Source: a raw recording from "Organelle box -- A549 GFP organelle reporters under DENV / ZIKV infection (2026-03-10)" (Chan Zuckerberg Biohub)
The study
Live A549 human lung adenocarcinoma cells, each well carrying one GFP-tagged organelle marker, are imaged in 3D every 6 h on a spinning-disk confocal, in two uninfected wells, one Dengue-virus well and one Zika-virus well. With this marker there are 31 uninfected, 16 Dengue and 15 Zika fields.

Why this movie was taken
It is one uninfected control field, from well A3, for comparison with infected wells; it was not chosen for what it shows and may be uneventful. Left: GFP-tagged ACTB, a marker for the actin cytoskeleton, as a maximum projection that may not span the cells' whole depth, reduced in size and shown with gamma 0.7; the brightest parts can saturate. Right: label-free phase of the same field, one plane, reconstructed from brightfield. 0.353 µm per pixel. Four frames, at 0, 6, 12 and 18 h after the first; no virus was added here, and filming began a few hours after virus was added to the infected wells. Cells can move, divide or detach unseen between frames. No correction for bleaching, drift or focus was added; contrast is fixed across the set. Fields of one well may overlap and are not independent replicates.

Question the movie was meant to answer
What do the ACTB signal, cell shape and cell number do over 18 h without virus, as a baseline for infected wells?

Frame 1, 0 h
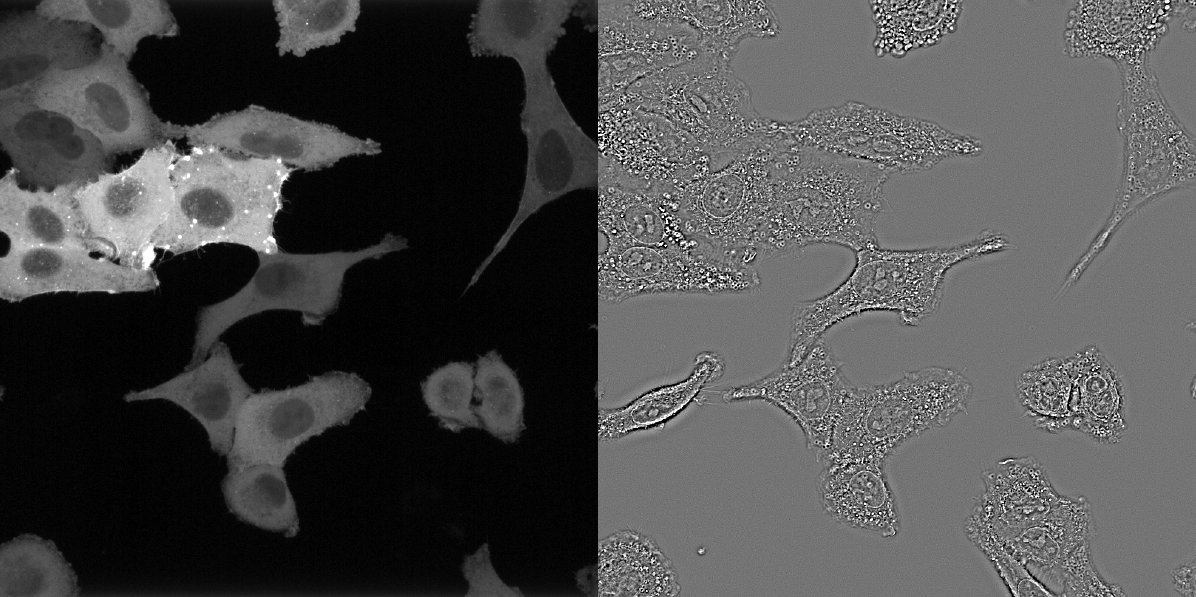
These A549 lung epithelial cells carry GFP on beta-actin, which cycles between soluble monomers and filaments. In migrating epithelial cells generally, Arp2/3 and formins assemble filaments that push out lamellipodia and filopodia, while myosin II pulls on bundles to retract the rear and round the cell for division. The marker reports both actin pools, so its diffuse signal is not a measure of filaments. The series asks how actin, shape and cell number behave without virus, so that normal migration, crowding and division are not mistaken for infection effects.

At the start the culture is sparse and attached: an epithelial island borders open substrate, where spindle-shaped cells stretch long processes that could be leading protrusions or unretracted tails. Most tagged actin fills the cytoplasm and is lower over the nuclei, with few clear stress fibres. A few neighbours in the island are far brighter, with fine spikes and dense patches at their free edges and scattered puncta; these may be ruffles, actin on vesicles or aggregates from high expression. Several cells obvious in phase show almost no GFP, so brightness differs between cells before any treatment effect. Two small, closely apposed cells are probably recent daughters, though no division has been seen.

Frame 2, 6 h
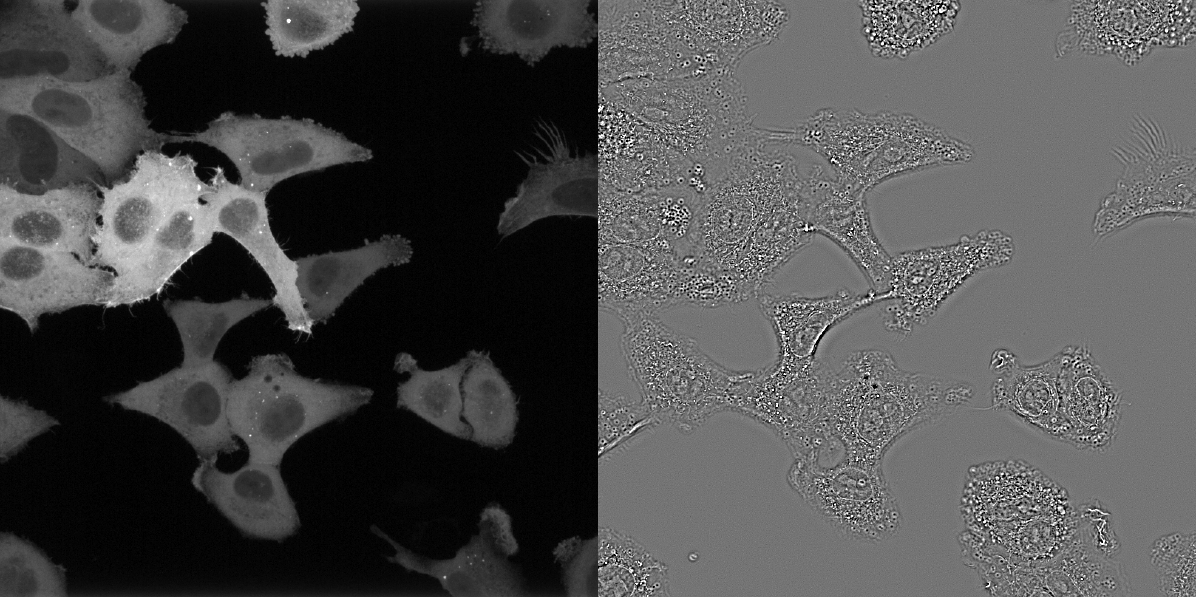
Over six hours the cells remodel their actin as they migrate, and two have probably divided unseen. The highly expressing group has gone from four nuclei to five: where one broad cell carried dense edge patches, there are now two smaller nuclei, one in a cell stretching a spiky-tipped process away from the island. Below it, two dim cells joined by a thin strand stand in place of one spindle cell. In each case division and separation of daughters is the likeliest reading, but migration could mimic it.

The loss of most edge patches argues against fixed aggregates and fits dynamic ruffles, perhaps dismantled at mitosis. At the edge of the field, a cell has lost its long tail and bears long spikes facing its former neighbour, probably retraction fibres left as it pulled away. Another cell has dark, round vacuoles beneath a ruffled edge, possibly macropinosomes. The putative daughter pair stays together but has spread and begun protruding.

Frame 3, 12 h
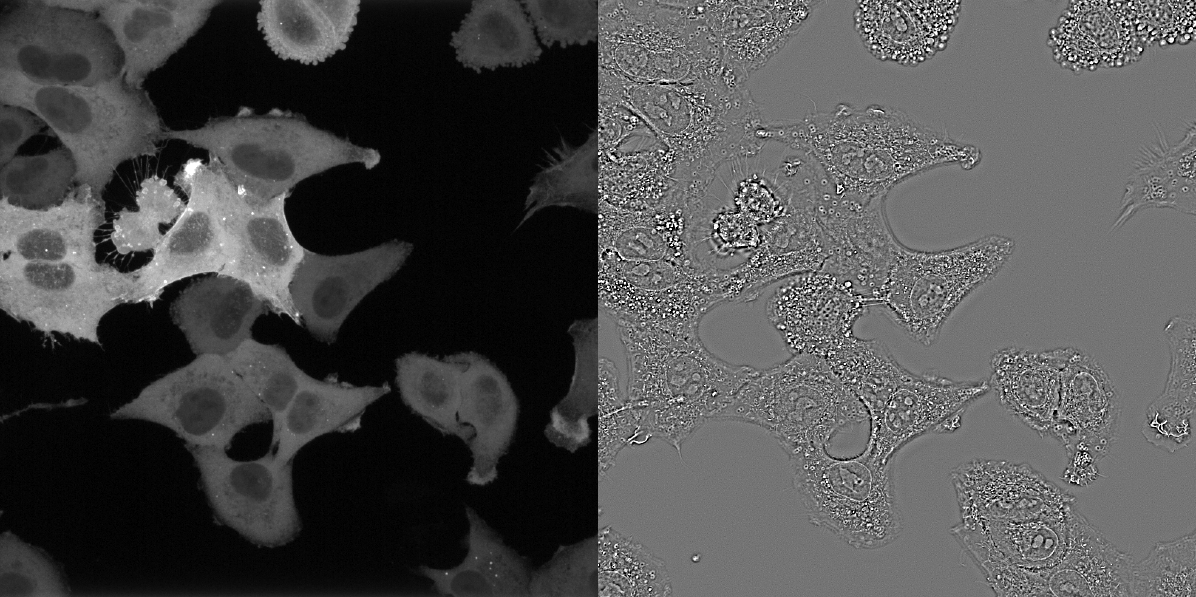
One of the highly expressing cells is now caught in cytokinesis, the first division seen directly here. It was spread with a clear nucleus at 6 h; now it is pinched to about 9 µm between lobes about 17 µm wide, has no visible nuclear outline and stands out strongly in phase. Thin retraction fibres run from it to the edges of its old footprint, so rounding left it tethered. Actin-rimmed blebs crowd the outer poles, probably relieving pressure while RhoA-driven actomyosin tightens the waist; in HeLa cells, anaphase blebs are likewise concentrated at the poles (PMC8065111). Tagged actin is only slightly brighter across the waist than in the lobes. Since beta-actin filaments build up at the furrow in other human cells (PMC5691081), the soluble pool may be masking the ring.

Dense actin patches have returned at the free edge of the bright cell beside the dividing one, after most such patches had gone by 6 h. This supports ruffles that come and go rather than one lasting loss.

The vacuolated cell has been replaced by two small, adjacent nuclei without its vacuoles, so it probably divided unseen, though failed cytokinesis would also leave two nuclei. The dim cell below the bright group has broadened and lost its concave sides, while a cell at the field's edge keeps only a thin tail in view, consistent with migration outward. Division and motility thus continue without virus, and rounding, blebs and spikes alone would not indicate infection.

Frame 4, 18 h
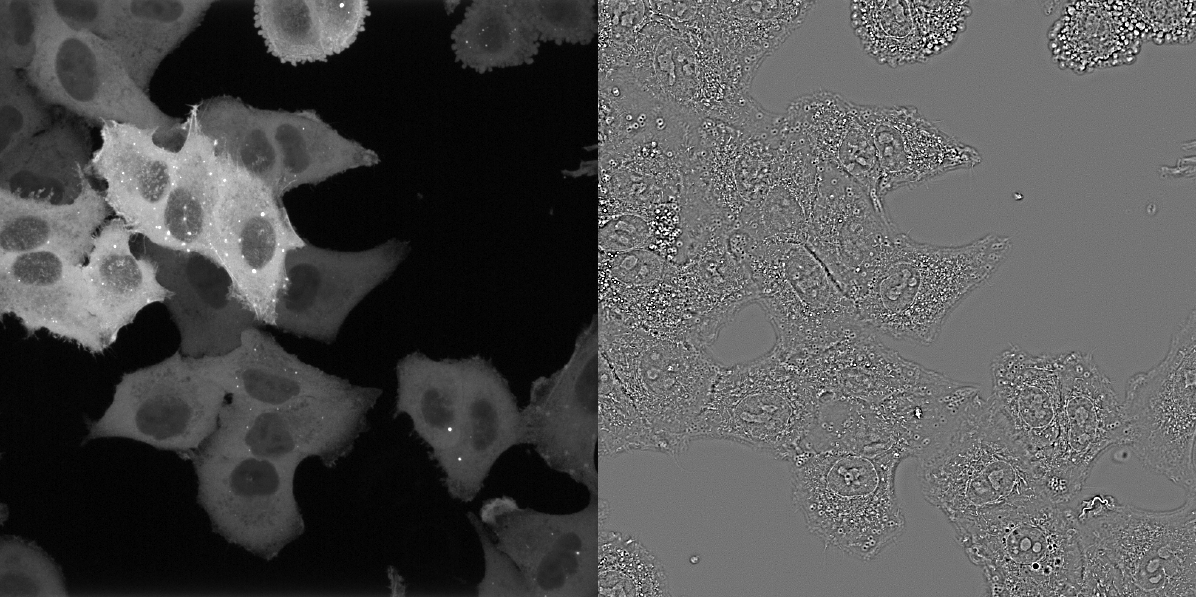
The dividing cell has probably completed cytokinesis and its daughters have respread. The two lobes are gone, and the highly expressing group now has six interphase nuclei: four from before, plus one on either side of the old division site. The daughters have refilled most of the gap once crossed by retraction fibres, probably as mitotic contractility gave way to adhesion and Arp2/3-driven protrusion; in other cultured cells, daughters respread along such fibres into the mother's footprint (PMC7614879). The cell above now shows two separate nuclei, but this need not be a new division. Its nucleus was already two-lobed at 0, 6 and 12 h, with two outlines in phase at 0 h, and its tapered tip is unchanged. Two nuclei moving apart, or a neighbour sliding in, would explain it as well.

The gap in the lower cluster has closed, and a cell from the field's edge now touches the paired daughters, so spreading and migration are knitting the sparse culture together. The spiky edge cell has almost left view. Bright puncta are again as numerous in the high expressers as at 0 h, after a dip between, but no larger; they may be actin on vesicles or aggregates.

Over 18 h, this uninfected field shows proliferation, changing shapes and persistently uneven ACTB signal, with no clear death. Cells cover about 63% of the field, up from 46%; migration across its borders makes simple cell counts unreliable.

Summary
A549 cells draw on a common pool of actin to spread, migrate and divide. Generally, Arp2/3 and formins build protrusions, while myosin II retracts tails, rounds mitotic cells and closes the cleavage furrow. GFP-ACTB reports monomers as well as filaments, so its diffuse cytoplasmic signal does not measure assembly.

At 0 h, an epithelial island and scattered spindle-shaped cells occupied a sparse substrate, and a few neighbours expressed far more tagged actin than the rest. By 6 h, most dense edge patches in that group had disappeared, shapes had changed, and extra nuclei suggested unseen divisions. At 12 h, one bright cell was caught in cytokinesis, blebbing at its poles and tethered by retraction fibres, while dense patches had returned at a neighbour's edge. By 18 h, its probable daughters had respread, and the bright group held six nuclei, up from four. Spreading, migration and division had closed several gaps, leaving a more connected culture. The forces and assembly pathways behind these changes were not measured.

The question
This movie answers partly. ACTB stays mainly cytoplasmic and very uneven between cells in all four frames, and the bright group's typical brightness changes little. Its edge patches and internal puncta fluctuate: both dip at 6 h, patches return at 12 h, and puncta regain their 0 h numbers by 18 h without growing larger. Shapes shift from many spindles and free tails toward broader, contacting cells, with rounding at division (12 h); cells at one border keep knobbly rims throughout without dying in view. Cells cover about 46, 51, 57 and 63% of the field in successive frames, and two other uninfected fields also fill in (37 to 52% and 50 to 67%). Cell number probably rises: the bright group goes from four to five nuclei by 6 h and reaches six by 18 h, and only one division was seen directly. No clear death appears. Traffic across the borders, six-hour gaps and ACTB-dim cells prevent a reliable total. Three control fields cannot define well-to-well variability, and no comparison with infection was made.

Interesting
1. The bright group stays bright through probable divisions, while some neighbours visible in phase remain almost unlabelled. Tag expression may be heritable within lineages, through differences in copy number or silencing. I am moderately sure of the pattern but not the cause. Frequent imaging with lineage tracking, then sorting and regrowing bright and dim cells, would test it.

2. A nucleus in the cell above the bright group is two-lobed from 0 to 12 h, and two separate nuclei lie there at 18 h. The cell may have been binucleate from the start, with the nuclei moving apart, though a late division or an arriving neighbour remains possible. I am confident of the earlier lobes, not of the cause. A nuclear marker and a membrane marker imaged every few minutes would decide, and would stop binucleate cells from inflating division counts.

3. Dark round bodies up to about 3 µm across lie beneath a ruffled edge at 6 h and are gone from that region at 12 h; similar bodies appear in phase in an almost unlabelled cell at 18 h. They exclude tagged actin at 6 h and look darker in phase than the dense nucleoli, which hints at fluid-filled vacuoles such as macropinosomes. Lipid droplets are usually optically dense, but focus can invert this contrast in a single plane. I am confident they are present, but not of their identity. Fluorescent dextran uptake, a lipid dye and minute-scale imaging would distinguish them.

